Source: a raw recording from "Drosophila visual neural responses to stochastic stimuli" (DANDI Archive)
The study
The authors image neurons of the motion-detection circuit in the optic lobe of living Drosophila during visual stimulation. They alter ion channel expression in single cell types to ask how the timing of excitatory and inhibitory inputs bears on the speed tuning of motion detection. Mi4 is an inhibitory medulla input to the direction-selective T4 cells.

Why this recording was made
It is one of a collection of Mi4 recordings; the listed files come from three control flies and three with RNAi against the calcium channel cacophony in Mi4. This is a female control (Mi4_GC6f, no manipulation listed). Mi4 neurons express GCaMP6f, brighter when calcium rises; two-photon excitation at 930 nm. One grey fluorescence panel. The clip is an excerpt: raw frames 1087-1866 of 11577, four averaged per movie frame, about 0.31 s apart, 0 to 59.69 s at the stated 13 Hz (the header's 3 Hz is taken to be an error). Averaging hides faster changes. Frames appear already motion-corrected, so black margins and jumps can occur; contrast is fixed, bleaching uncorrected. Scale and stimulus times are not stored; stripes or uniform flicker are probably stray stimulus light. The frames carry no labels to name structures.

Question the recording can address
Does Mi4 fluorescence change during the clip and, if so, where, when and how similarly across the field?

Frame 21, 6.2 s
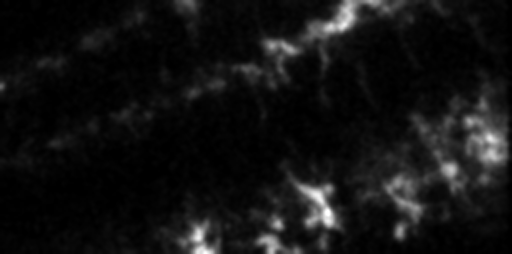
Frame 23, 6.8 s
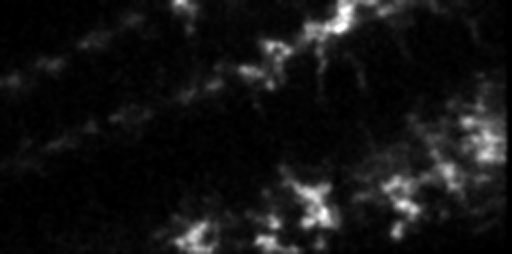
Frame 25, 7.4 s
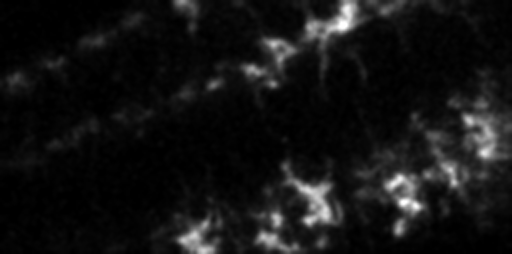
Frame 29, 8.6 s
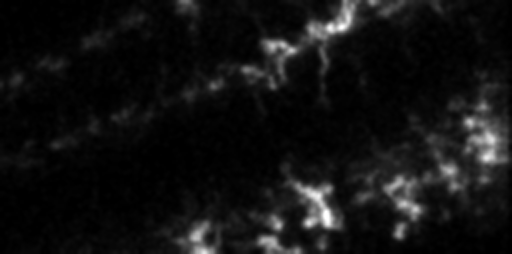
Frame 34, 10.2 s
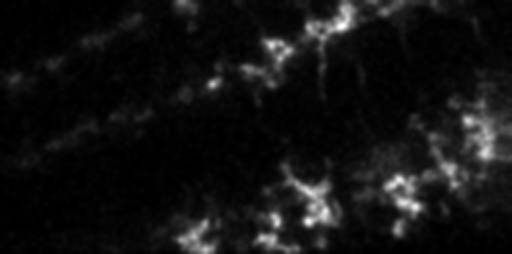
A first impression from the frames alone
Rise-then-shift events recur about every 8-11 s, before as well as during the stimulus. Seen: taking the later shifts of close pairs as one bout, displacements begin at about 6.2, 16.0, 23.7, 32.3, 43.1 and 52.6 s, giving intervals of 9.8, 7.7, 8.6, 10.8 and 9.5 s. Shared brightening precedes each one. The first three come before the stray light appears at 26.8 s. Inference: the spacing barely changes when a stimulus cycle of about 10 s begins. An endogenous slow rhythm of arousal or movement, perhaps entrained by the screen, could therefore explain much of the apparent visual locking. This weakens the simple reading that the stripe change triggers each event. Only six events are available, and grouping the pairs is a choice.

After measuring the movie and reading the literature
Evenly spaced brightenings mostly follow the screen's schedule
In one fly, patches of Mi4 nerve cells brightened and the tissue usually then shifted about every 7 to 11 seconds, but the last three of the six events start with a ten-second screen cycle and the first three are too few to show an internal rhythm.

What could not be tested comes first: there is no stimulus log, no record of behaviour, no structural channel, and only 780 of 11577 raw frames. Causes below are therefore inferred.

Mi4 cells carry ON signals to T4 and should respond to screen changes (established knowledge). The first reader listed six 'brightening, then shift' events 8-11 s apart, three before stray light appeared, and suggested an internal rhythm posing as visual locking.

Seen: 5 of 6 listed shifts exceed 6 MAD; the 43.1 s one does not reach 4 MAD. In 5 of 6 events several arbors brighten before the shift; at 23.7 s most rise with it. Some arbors do not share the rise and one dims at shifts, as focus change would give. The even spacing depends on folding strong shifts at 8.6, 18.2 and 24.6 s into neighbouring bouts.

A faint background stripe reveals a screen cycle of about 5 s steady and 5 s changing from 26.8 s. In this fly 3 of 3 stripe losses are followed by brightening (p = 0.028). In two RNAi flies 11 of 11 are, with no strong shift after any, although circular-shift tests within those flies are not significant (0.35, 0.30). A third fly gives only 2 of 4. The link is thus well supported in this clip, and suggestive elsewhere. Two of the five shift intervals lie within this regime and one spans the change.

That leaves three early events. Random placement fits their two gaps in 4-13% of draws. Their rises fall at phases 2.9, 3.1 and 0.5 s of the later cycle, against 0.0-0.2 s for the later three. Evidence on the other side: brightness and movement before the light exceed a simple noise model near this period (p = 0.003, 0.014), and movement does in two other flies (p = 0.002, 0.022). With under three cycles, picked after viewing, I do not take this as a rhythm, but it is why the idea keeps 7-10%.

The early part may not be stimulus-free. In rec_15982830, with low stray light, 3 of 3 bursts sweep across the field in order, like a moving probe (inference). The main clip's early events show no sweep, so spontaneous movement or arousal remains plausible. Related behaviour-linked optic lobe activity is known.

Processing: averaging four frames and the short excerpt hide true onset order below about 0.3 s and limit the cycles; prior motion correction can hide or create jumps; a single plane cannot separate focus change from calcium. These could distort shift sizes and leads, but not easily create the stripe-timed rises.

The source paper could not be opened. The claim of one rhythm is not supported; stimulus timing plus a few early bouts is enough.

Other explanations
1. Endogenous rhythm of arousal or movement, entrained by the screen (about 10%). For: 3 of 6 events precede the stripe; the AR(1) tests above. Against: two pre-light gaps only, chosen after viewing; strong shifts inside the supposed gaps; phase changes when the cycle starts; pairing in 0 of 5 other movies. Untested: dark and static periods of the full recording.

2. All six events are visual, the first three driven by a stimulus that leaves little stray light (about 15%). For: in rec_15982830, with low stray light, 3 of 3 bursts sweep across the field, once one way and twice the other (rank correlation -0.91, +0.90, +0.99 at about 36, 46 and 54 s). This resembles a moving probe (inference), so low stray light does not prove no stimulus. Against: 0 of 3 early events in the main clip show a significant sweep; a full-field stimulus would not sweep either.

3. The brightenings are mainly motion or focus artefact (about 5%). For: lo390 dims at shifts and part of each rise comes at or after the shift. Against: in 5 of 6 events several regions rise before the shift, and the 42.2 s rise has no strong shift. There is no structural channel to settle it.

4. Stripe loss is only smearing by tissue movement or motion correction. Against: it persists in low-motion frames, and background frame-to-frame SD is higher in 'off' epochs (18.2 v 6.1), as flicker would give. Registration shifts in the raw file were not available.

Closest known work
Nearest opened: PMC3012687 (passages). Optic lobe recordings in tethered Drosophila: activity waxes and wanes over seconds with orientation choice, and torque favours one side for 3-20 s, under unchanged visual input. Same: behaviour-linked, seconds-scale optic lobe activity. Differs: electrodes probably in the lobula plate, flying flies, competing motion, no Mi4 calcium, variable period. Left as new: only the untested idea of a roughly 8-10 s Mi4 rhythm before stimulus-locked events, which this clip does not establish.

PMC9651947 (passages opened): a shared response gain weakly and negatively linked to walking; a structural channel separates movement from activity. Differs: downstream cells, suppression.

PMC4443275 (passages opened): an octopamine agonist alters blowfly H1 tuning; related only by state dependence.

PMC13211874 (passages opened): medulla neurons give transient-plus-plateau responses to light onset; not Mi4.

Strother et al. 2018 on behavioural state and the ON pathway is a lead from memory; PMC5776785 (id from memory) was not available.

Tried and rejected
Ordered sweep in the main clip's early events: none found (0 of 3), while the same approach, with burst centroids in place of half-rise times, found 3 of 3 sweeps in rec_15982830.

22.2 s as a shared onset: rejected; regions rise between 22.5 and 24.0 s.

Stripe fits in rec_15982830 (r = 0.20) and rec_15982666 (r = 0.15): unresolved, so their transition counts (2 of 6 each) are not used; they are reported as not supporting the link.

rec_15982830 movement: registration fails across its signal drop, so its movement was not judged; its 'no paired events' rests on the sweeping bursts.

AR(1) null: reported for and against, but too simple for pulse-like signals.

Correction to the first version: the early events were picked after seeing the clip, not in advance.

